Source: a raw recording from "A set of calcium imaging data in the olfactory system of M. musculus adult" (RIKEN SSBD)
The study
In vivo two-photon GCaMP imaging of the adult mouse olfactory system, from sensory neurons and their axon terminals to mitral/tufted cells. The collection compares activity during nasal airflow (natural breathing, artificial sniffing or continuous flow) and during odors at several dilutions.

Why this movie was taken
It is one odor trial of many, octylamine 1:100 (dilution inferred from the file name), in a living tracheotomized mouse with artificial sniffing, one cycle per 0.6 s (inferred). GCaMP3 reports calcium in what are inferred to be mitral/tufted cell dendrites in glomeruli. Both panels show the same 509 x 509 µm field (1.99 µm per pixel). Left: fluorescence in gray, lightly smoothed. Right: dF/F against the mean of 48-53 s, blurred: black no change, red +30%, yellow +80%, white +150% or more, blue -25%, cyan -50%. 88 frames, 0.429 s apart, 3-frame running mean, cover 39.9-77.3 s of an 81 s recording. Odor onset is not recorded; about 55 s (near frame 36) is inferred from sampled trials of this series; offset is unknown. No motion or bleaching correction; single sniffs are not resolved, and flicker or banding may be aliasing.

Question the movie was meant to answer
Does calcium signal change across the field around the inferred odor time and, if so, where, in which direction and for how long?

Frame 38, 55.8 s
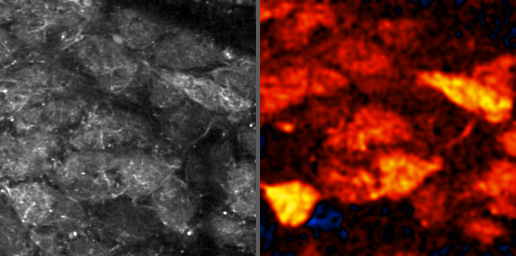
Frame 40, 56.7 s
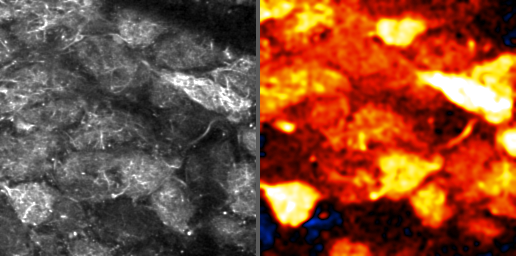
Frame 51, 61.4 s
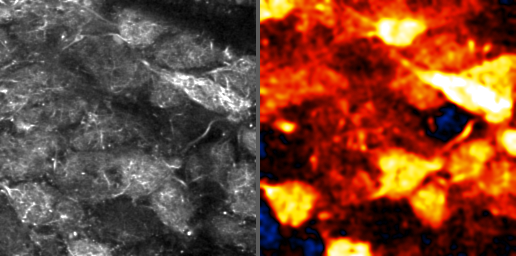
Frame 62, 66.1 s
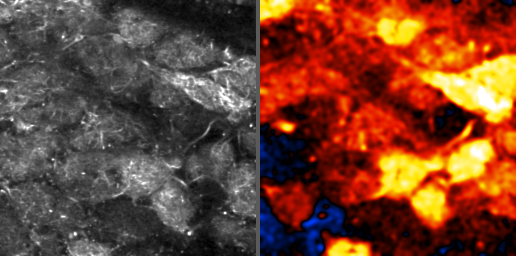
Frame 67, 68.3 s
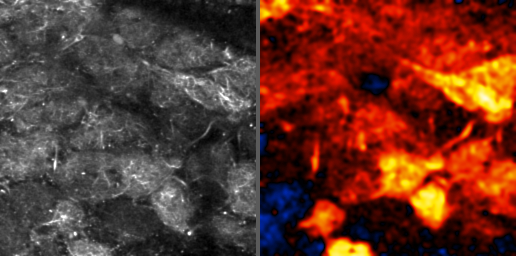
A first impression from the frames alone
One small glomerulus reverses sign repeatedly: dip, burst, dip, burst at the presumed odor end, deeper dip. Seen: this tuft is below rest at 55.8-56.7 s, raised at 58.0-60.1 s, low at about 63-67 s, about 50-60% up at 68.3-71.7 s, and below rest again by 75-77 s. Neighbours show at most one or two of these phases. The early leader next to it is high while this tuft is low, and low while it bursts at 68 s. Inference: a reciprocal inhibitory pair, rebound from inhibition, or an off-response in the sensory input itself. The early burst at 58 s overlaps high activity in the early leader, so a strict push-pull fails and at least two drives are needed. Earlier notes say one repeat trial shows the late burst without a preceding dip, which weakens simple rebound.

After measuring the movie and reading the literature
A glomerulus that fires early and after odor
In one mouse smelling octylamine, one small cluster of nerve endings lit up early and again as most of the field was shutting off, in all three trials seen, with dips below rest before and between the flashes in only two of them.

No stimulus trace, blank trial, odor-duration series or input imaging exists here, so the link to odor offset and any mechanism are inferences. What is seen concerns one tuft in one mouse over three trials.

Most glomeruli in the field rise at odor onset and many fall together near 68 s. One small tuft beside the early leader behaves differently. In the main movie (trial 9) it dips to -11%, bursts to +84% at 58 s, sinks to -17% by 67 s, bursts again to +73% near 68.7 s and ends at -24%. All three dips exceed the deepest of 500 pre-stimulus regions of the same shape, the first only modestly (-7.7% against -5.2%). The tissue did not move and a bright spot just outside the tuft stayed constant. Frame averaging and blur could shift times by about a frame but could not place two bursts in one tuft.

The two bursts repeat in 3 of 3 trials; the dips repeat in 2 of 3. Trial 7 has a delayed early burst, no dip beyond noise and a lower resting level, yet bursts late by +69%. The late burst has its half-rise at 67.4-67.9 s, close to a field-wide transition in which 448-479 of 961 blocks fall and 31-47 rise. The tuft is the only large area rising there in every trial; a thin process about 120 um away also rises and shares both bursts, suggesting cells of the same glomerulus.

An odor-offset response is the best reading, at 75%. Against it, the tuft leads the field's half-fall by 0.2-0.7 s, which slow indicator decay may explain but does not prove. An airflow change at that moment would look the same. Reciprocal inhibition with the early leader is unlikely: they decline together from 60 to 67 s in 3 of 3 trials and oppose each other consistently only at the transition. Rebound from suppression remains possible, since the tuft is falling before the burst in every trial, but the burst does not need a dip below rest and its peak does not grow with dip depth. Intermediate-concentration tuning is not excluded, though the tuft's first rise lags the field by 1.3-2.4 s.

The nearest work opened is PMC3578271, which shows OFF responses and rebound in juxtaglomerular neurons and varied odor duration to prove it. Suppressed and biphasic glomerular input is also known (PMC8059884). What remains is an early and a late burst in one tuft, with variable dips: a new case of a known kind. The source figure could not be checked.

Decisive tests: vary odor duration and dilution, run blank valve trials, and image glutamate with calcium in this tuft.

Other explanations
1. Reciprocal inhibition with the early leader: about 10%. For: opposite at 67-70 s (r -0.96, -0.93, -0.60). Early opposition at 55-57 s is inconsistent (-0.38, 0.02, -0.77), and at 57-60 s too (-0.30, 0.35, -0.98). Against: in-phase decline at 60-67 s in 3 of 3 (0.93, 0.96, 0.89); overall r 0.27, 0.01, -0.14.
2. Tuning to an intermediate concentration, excited once on the way up and once on the way down: about 20%. For: mirror-like order; rise-then-fall tuning is reported. Against: tuft half-rise lags the field's by 1.25, 1.31 and 2.37 s, and its peak comes when the field is already at its maximum. A cubic of some single block reaches R2 0.65, 0.68 and 0.80, but at a different place each trial and chosen from hundreds. Nasal concentration is unknown.
3. OFF response or recovery from block in the sensory neurons: overlaps with the best explanation; about 20%; untestable here.
4. Change of airflow or sniff at 67-68 s, including valve-linked flow, rather than odor removal: about 15%. No airflow trace and no blank trial. Field-wide falls favour odor removal.
5. Motion, axial shift or neighbour glow: under 3%. The 3-frame running mean, blur and missing offset subtraction can shift onsets by about a frame and shrink amplitudes; they cannot create two bursts confined to one tuft. Aliasing of 0.6 s sniffs by 0.429 s frames gives a 1.5 s beat, much faster than 5 s phases (arithmetic, not measured).

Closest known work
PMC3578271 (opened, passages read) is the nearest: mouse juxtaglomerular neurons show OFF responses whose latency follows odor duration, and 4 of 7 odor-inhibited cells rebound after odor. Same: offset excitation and rebound in the glomerular layer. Different: cell bodies of juxtaglomerular neurons, with offset tested by duration; here a mitral/tufted tuft (inferred) has an early burst as well, and offset is only inferred. What is left as new is that combination in one tuft.
PMC8059884 (opened, passages): suppressed or biphasic glutamate input to mitral/tufted dendrites (3.5% of glomerulus-odor pairs biphasic); suppression in calcium nearly always matches glutamate. Same: mixed sign in a glomerulus. Different: short odors; no offset burst in the passages read.
PMC11908152 (opened, passages): rise-then-fall concentration tuning in nearly half of mitral/tufted glomeruli; bears on rival 2; offset not covered in passages read.
PMC8127944 (opened, passages): analyses 1 s past the plume because tufted cells can rebound after inhibition.
PMC3610170 (opened, passages): sniff bursts can mimic offset responses in awake mice.
PMC4219419 and PMC5890244: opened, keyword passages only, nothing matching.

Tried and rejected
First automatic mask merged the tuft with an active glomerulus below and hid the dips; replaced and repeated leave-one-trial-out, same result. Push-pull with the leader: not supported. Below-rest dip as a requirement for the burst: fails in trial 7. One shared drive through a fixed curve: no common driver found. Two-hump block test: found the tuft in trials 9 and 8 but not, apart from one edge block, in trial 7. Tuft as the only riser at the transition: rejected, a thin process and two weak areas also rise in 3 of 3. Axial shift and motion: rejected. Opening trial 6: not in the list.

